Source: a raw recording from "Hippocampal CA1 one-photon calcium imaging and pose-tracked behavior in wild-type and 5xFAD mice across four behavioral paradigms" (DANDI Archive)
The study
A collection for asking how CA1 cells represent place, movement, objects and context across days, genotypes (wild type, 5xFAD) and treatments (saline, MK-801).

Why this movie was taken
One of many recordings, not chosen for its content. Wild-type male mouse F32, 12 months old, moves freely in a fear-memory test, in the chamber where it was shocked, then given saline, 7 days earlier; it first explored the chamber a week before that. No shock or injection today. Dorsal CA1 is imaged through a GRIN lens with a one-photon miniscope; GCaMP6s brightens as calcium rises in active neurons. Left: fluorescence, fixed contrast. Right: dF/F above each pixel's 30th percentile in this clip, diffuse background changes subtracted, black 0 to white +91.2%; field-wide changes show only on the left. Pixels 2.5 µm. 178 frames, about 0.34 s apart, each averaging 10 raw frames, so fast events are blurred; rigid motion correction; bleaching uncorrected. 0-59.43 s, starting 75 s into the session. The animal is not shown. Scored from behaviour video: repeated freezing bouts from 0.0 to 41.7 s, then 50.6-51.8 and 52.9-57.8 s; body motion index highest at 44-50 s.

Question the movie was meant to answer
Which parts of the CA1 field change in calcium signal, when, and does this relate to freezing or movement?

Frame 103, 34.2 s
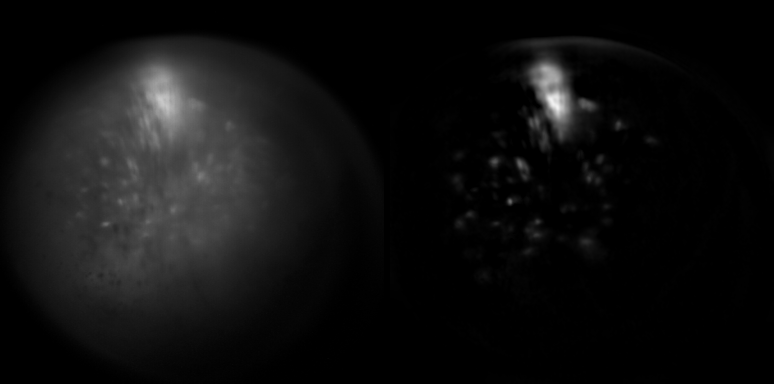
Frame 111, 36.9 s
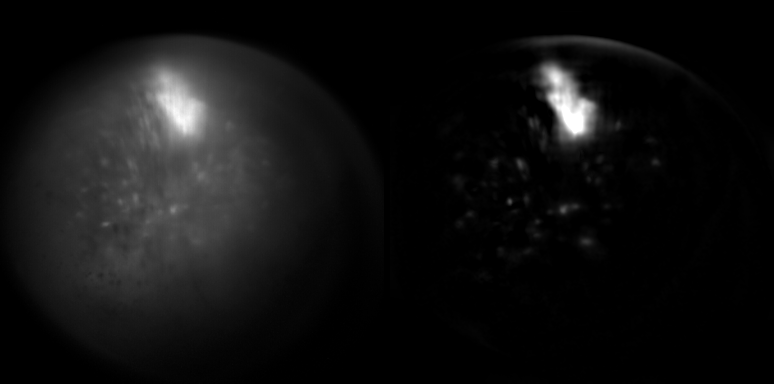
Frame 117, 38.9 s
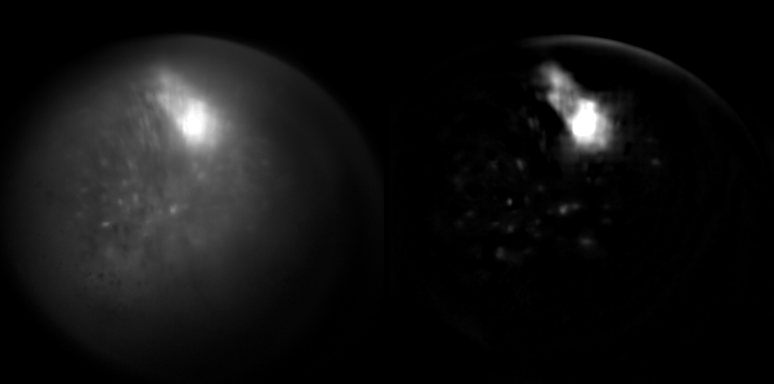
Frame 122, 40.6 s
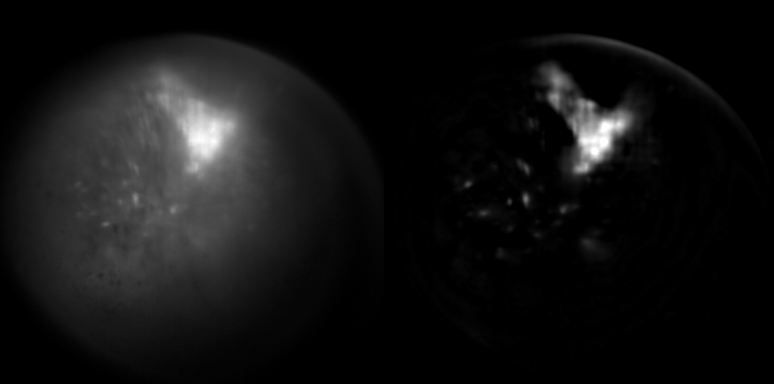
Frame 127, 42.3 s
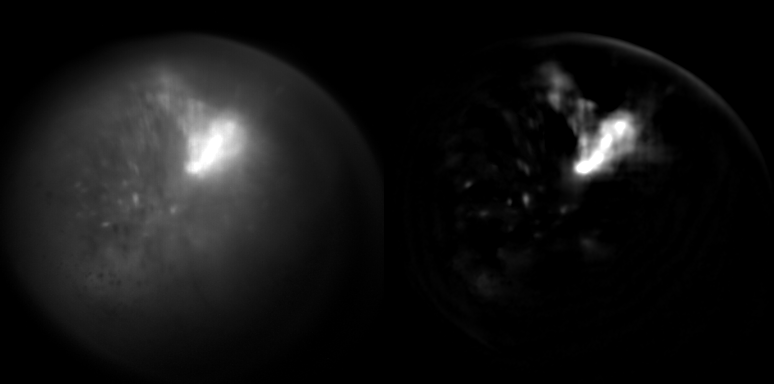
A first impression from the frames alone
Wave speed, long-lasting beads in its wake and the CAG promoter leave an astrocytic contribution open. Frames: after the front passes, compact spots stay raised for many seconds. One in the starting tissue, crossed by about 34-37 s, is still visible at 53.7 s, and the curved row lit by 44 s persists until about 57 s. First-event tissue is also still raised at 30-32 s, 7-9 s after its peak. Known: GCaMP6s signals after brief neuronal firing usually decay within a second or a few, whereas astrocyte calcium lasts several to tens of seconds and intercellular astrocyte waves often travel at roughly 10-30 µm/s; CAG can label some astrocytes (PMC8426581). Inference: the wake may be astrocytes joining the wave, or neurons that keep firing or clear an unusually large calcium load slowly. The notes name glia for the diffuse glow but treat the wave as mainly neuronal.

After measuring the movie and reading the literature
Afterglow behind CA1 wave decays like ordinary transients
After a slow wave of calcium crosses part of one mouse's hippocampus, single spots stay bright for several seconds, but they fade no more slowly than the separate flashes in the same recording, so the afterglow gives no evidence for or against astrocytes.

What could not be tested comes first: cell type and cause. I have no histology, voltage or neuron-only indicator, and no other movie with a wave (0 of 5 opened). All claims about the wave concern three events in one clip of one mouse.

The first reader saw the afterglow correctly. After subtracting a local annulus and using an early baseline, the start-tissue spot falls from 20 grey levels at 38 s to 4.5 at 53.7 s, and three curved-row sites fall from 12-22 to 2-4 by 57 s. Noise is near 0.1-0.3. Across 44 wake spots the median fraction left is 0.53, 0.23 and 0.10 after 5, 10 and 15 s. This is a fading tail. The display filter did not make it, and averaging ten frames cannot make tails of seconds.

The argument from persistence to astrocytes needs the wake to outlast ordinary transients. In the matched test it does not: 28 wave-linked and 108 isolated events share a half-decay of 3.36 s, and 0 of 28 exceed the isolated maximum. Four of five other movies decay at 2.7-3.0 s without a wave; F12 at 1.0 s shows that the method can return fast values. An earlier unmatched comparison favoured a longer wake (0.44 against 0.29 left at 5 s); matched, it is 0.30 against 0.33. One 10 s value still leans that way (0.22 against 0.10, untested). Spots that re-rise or saturate were excluded, so repeated firing in some cells remains possible. Published AAV-GCaMP6s half-decays in cortical neurons reach 1.8 ± 1.1 s, shorter than here.

Speed does not separate cell types. The main event runs at 16-20 µm/s, inside both the 10-30 µm/s quoted for astrocyte waves and the 5-25 µm/s of microwaves after AAV indicator expression, the nearest known result. Events 1 and 3 give 7-13 µm/s by peak drift but 50 and 134 µm/s by onset fit, so only one of three events is firmly slow. Diameter is below the published range.

Evidence for neurons is thin: 8 of 44 wake spots had a centred earlier transient against 24 of 400 control sites, and 36 did not. Wake spots are also larger than pre-wave cells.

I conclude that the wake is ordinary indicator decay for this recording (about 85%), and infer that the main event is a mainly neuronal, overexpression-type microwave (about 65%). Astrocytes stay possible because CAG is not neuron-specific, but the wake is not evidence for them. What is left as new is one microwave-like event with a CAG vector in one-photon imaging.

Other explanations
1. Astrocytes join the wave and carry part of the wake (about 12%). For: CAG is not neuron-specific, and some presumptive astrocytes were labelled by systemic PHP.eB-CAG-GFP; the speed fits the 10-30 µm/s quoted for astrocyte waves; larger spots, and 36 of 44 without earlier transients. Against: 0 of 28 wave half-decays exceed the isolated range; in awake CA1 astrocytes activated nearly together across the field. Equal decay does not by itself exclude astrocytes, since the isolated spots were not typed either.
2. Neurons that keep firing or clear a large load slowly (about 15% as an extra process). For: unmatched fraction left 0.44 against 0.29, 10 s value 0.22 against 0.10 by one method. Against: gone when matched, 0.30 against 0.33.
3. Spreading depolarization or seizure wave (about 5%). Cortical SD astrocyte waves run at 77.5 µm/s, the kainate CA1 wave at about 1 cm/min with a 1-3 min wake; event 2 is much slower. Events 1 and 3 are not excluded by speed. No EEG.
4. Processing artefact. Rejected for persistence: the tail is in the raw left panel and needs neither the 30th-percentile baseline nor the 50-px filter. Ten-frame averaging (0.34 s) cannot make tails of seconds, though it hides fast firing that might feed them. One-photon projection and scatter inflate the regional glow and spot size, and overlap could mix cells or depths in one spot. The 59 s excerpt limits the search for earlier transients.

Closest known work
Nearest: PMC11265795 (opened), aberrant Ca2+ microwaves in CA1/CA3 after AAV indicator expression, 5-25 µm/s, 200-300 µm, plateau-like. Same: region, speed of event 2, confined travelling form, titre. Differs: synapsin promoter and two-photon there; CAG, one-photon, freely moving here. It says other promoters are not excluded. No single-cell wake decay in the passages I read.
PMC4177405 (opened): AAV-GCaMP6s half-decay in cortical neurons 0.51 s and 1.8 ± 1.1 s; ours is longer (3.4 s) and averaged over 0.34 s.
PMC11089000 (opened): CA1 astrocytes activate quasi-simultaneously, unlike this front.
PMC8037646 (opened): astrocyte SD waves, 77.5 µm/s; cites 10-30 µm/s for ordinary astrocyte waves.
PMC4770289 (opened): miniscope CA1 wave after kainate, about 1 cm/min; faster, drug-evoked.
PMC8426581 (opened): some presumptive astrocytes with CAG; systemic PHP.eB, not local AAV-DJ.
PMC10998915 (opened): seizures from viral GCaMP6s in dentate gyrus; no wave in the passages read.
Left as new: one microwave-like event with a CAG vector in one-photon imaging, and wake decay equal to that of isolated transients.

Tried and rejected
Baseline or background artefact: rejected. Spots (150,106) and (159,127), first picked as start-tissue wake, were bright before the wave and are not wake. The loose count of wake spots with earlier transients (23 of 37) failed its control: 16 of 44 against 98 of 400, p=0.10, without a centring test. Longer wake by fraction left (0.44 against 0.29) failed the matched test (0.30 against 0.33). The apparently shorter wave decay (2.7 against 3.7-4.0 s; tau 5.0 against 7.2 s) also failed it, so I no longer claim the wake is faster. Same-spot pairs (10) scatter too widely, some at the 40 s fit limit, and are not used. Without background subtraction only 15 wave events pass, and these leave less at 5 s (0.20 against 0.31), but that measures regional glow. F20 clusters as a second travelling wave: no coherent front.

